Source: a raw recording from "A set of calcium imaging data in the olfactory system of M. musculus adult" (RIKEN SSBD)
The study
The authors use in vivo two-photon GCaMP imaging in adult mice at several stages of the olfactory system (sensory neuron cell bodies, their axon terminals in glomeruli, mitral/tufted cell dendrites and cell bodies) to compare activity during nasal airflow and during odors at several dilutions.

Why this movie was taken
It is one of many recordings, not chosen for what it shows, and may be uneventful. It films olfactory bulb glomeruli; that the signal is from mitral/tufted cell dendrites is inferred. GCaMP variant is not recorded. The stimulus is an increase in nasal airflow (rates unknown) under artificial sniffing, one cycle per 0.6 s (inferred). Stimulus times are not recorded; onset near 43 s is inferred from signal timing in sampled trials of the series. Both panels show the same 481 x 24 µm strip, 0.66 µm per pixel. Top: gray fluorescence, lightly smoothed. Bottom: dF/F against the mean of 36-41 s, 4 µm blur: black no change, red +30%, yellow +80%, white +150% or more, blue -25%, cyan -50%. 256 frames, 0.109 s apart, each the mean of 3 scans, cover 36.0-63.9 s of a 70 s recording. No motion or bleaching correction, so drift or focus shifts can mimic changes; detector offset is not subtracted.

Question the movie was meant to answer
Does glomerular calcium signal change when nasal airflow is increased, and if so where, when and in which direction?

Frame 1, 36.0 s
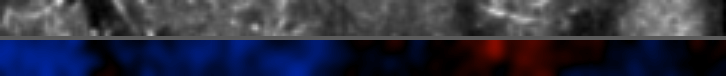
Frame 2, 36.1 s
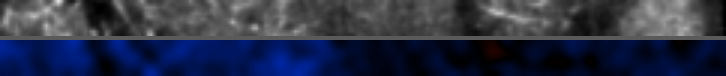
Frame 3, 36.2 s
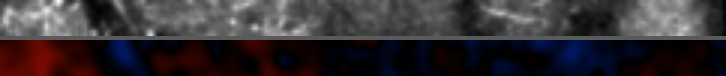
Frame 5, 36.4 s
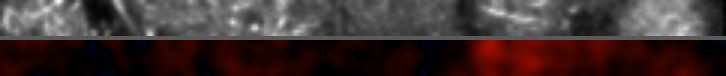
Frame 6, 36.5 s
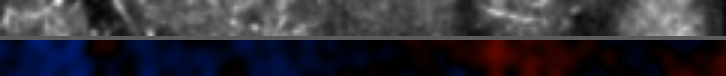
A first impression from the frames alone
Sniff phase differs between neighbouring glomerular territories and is not a smooth gradient: late right-hand tufts lie between earlier ones. The frames show right-hand tufts peaking about 0.15-0.2 s (roughly a quarter of the 0.6 s cycle) after the leftmost tufts, at rest and during the response. When the leftmost tufts are low (46.3, 48.7, 51.1, 53.5 s) the right-hand tufts are above baseline; when left-hand tufts are high (39.9, 49.5, 51.9 s) they are at or below it. New here: the weakly modulated far-right patch seems to follow the early left-hand phase (slightly high at 39.9 and 49.5 s, slightly low at 51.1 and 53.5 s), so the late territory sits between earlier ones. Inference: this suits receptor-specific input latency or local inhibition better than a wave or tissue tilt along the strip. Persistence through the response suggests that latency belongs to each glomerulus. Sniff-phase differences between bulb outputs are known; the cause here is not.

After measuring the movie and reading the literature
Neighbouring smell-relay areas pulse at different sniff times
In one strip of one mouse's olfactory bulb, neighbouring glomerulus-sized areas brighten at different, repeatable moments of each 0.6-second artificial sniff, with a late area lying between two earlier ones.

Calcium signals in this strip of olfactory bulb rise and fall once per artificial sniff. The first reader claimed that neighbouring territories do so at different phases and that the latest lies between earlier ones. That is confirmed, in one field: the right-hand tufts trailed the far-right patch in 22 of 22 two-cycle blocks in each of two trials. Cause could not be tested: there is no calcium-insensitive channel, axon-terminal movie, other sniff period or sniff trace.

The rhythm is 1.66 Hz. At rest, the tufts beyond the dark gap trail the leftmost tufts by about 25 ms, the right-hand tufts by 149 ms [140,159] and the far-right patch by 56 ms [39,75]; during the airflow response the lags are about 38, 177 and 59 ms. The far-right patch is therefore intermediate, not matched to the leftmost phase, and it trailed the tufts beyond the gap in only 18 and 19 of 22 blocks.

Several measurements limit the claim. Four constant levels explained 98% of lag variance only when transition columns were left out. Over all columns they explain 86-94%, no better than an equally complex smooth curve; five or six levels do slightly better, and a straight line fails at 34-55%. A simple gradient is excluded; sharp steps are supported only modestly. The far-right rhythm could be a blend of neighbouring signals, although that patch has its own response at odor onset. Axial motion and haemodynamics remain open at low probability. In-plane motion is too small, at most 0.15%. Frame averaging and blur act alike across the strip and could soften borders, not reorder territories.

The lags also appear at rest in the only other movie, an amyl acetate trial of the same strip, a repeat rather than a replicate. It weakens the idea that latency belongs to each glomerulus. Under odor the dim middle territory becomes strongly rhythmic at a phase far from its weak rest signal, which may be spillover. During airflow, two lags shift reversibly by 11-28 ms, but similar shifts occur in the odor trial.

The best reading is territory-specific phase of airflow-locked activity, with glomerular and mitral/tufted identity inferred. Input timing, local inhibition and cell-type mix cannot be separated. The nearest opened paper reports glomerulus-specific inhalation latencies of inputs. The probable source, known to me only by reference and memory, is titled for mechanosensory phase coding. What is left as new is little more than this strip's arrangement.

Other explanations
1. Wave or tissue tilt giving a simple gradient along the strip: against, a late territory lies between earlier ones in 22/22 blocks of 2 trials and a straight line fails. Under 3%. A complex smooth phase curve is not excluded: degree 6 fits as well as four steps.
2. Motion or focus: in-plane motion excluded in size and by equal lag on opposite gradients. Axial motion is not measured. About 4%.
3. Haemodynamic pulsation: strict 0.6 s period and low modulation in the left dark gap (1-2%) argue against; no calcium-insensitive channel. About 4%. The right dark gap (194-203) does carry D-like modulation, which suggests spillover there.
4. E's rhythm as a blend of A-like haze and D-like light: numerically possible (0.22 A + 0.15 D). Against: E has its own signal, rising +10% at odor onset while A fell 5% and D rose 1%; this does not prove that its rhythm is its own. About 15%, for E only; it would remove E's separate phase, not the A/B versus D difference.
5. Mitral versus tufted or depth differences: fits dispersed mitral phases; bright pixels in D lag dim ones by 10-20 ms. Compatible, untested.
6. Slower calcium kinetics in D: trough as well as peak is delayed (175 versus 42 ms at rest), which fits a real delay better; not excluded.

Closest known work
Nearest paper opened: PMC8059884 (passages read) states that OSN inputs respond with different latencies relative to inhalation 'in a glomerulus-specific and odorant-specific manner'. Same: timing differs by glomerulus. Differs: glutamate signal evoked by odor. Left as new against it: only the phase arrangement of this one airflow-driven strip.
PMC6397951 (passages read): glomerulus-specific onset latencies over about 150 ms in juxtaglomerular cells; odor-evoked, different cells.
PMC7378796 (passages read): baseline sniff-locking of OSN, tufted and mitral GCaMP signals with different preferred phases; passages read do not map neighbouring glomeruli.
PMC6597857 (passages read): diverse inhalation-linked latencies in mitral/tufted cells under artificial inhalation; clean-air responses rare, 0.25 Hz.
Iwata et al. 2017: not opened, no PMC id; probable source.

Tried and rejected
Linear gradient, wave or tilt; in-plane motion; colour-decoding artefact (gray panel agrees); off-frequency fits; duplicates and saturation. Not rejected: complex smooth phase curve, E's rhythm as a mixture, axial motion, haemodynamics. Processing: three-scan averaging (0.109 s frames) applies equally along the strip and cannot order territories; a line-scan delay along x is far too short and would be monotonic (inference). The 4 µm blur can soften borders and spread light a few pixels but not create a late territory between early ones. The excerpt 36-63.9 s was used whole.

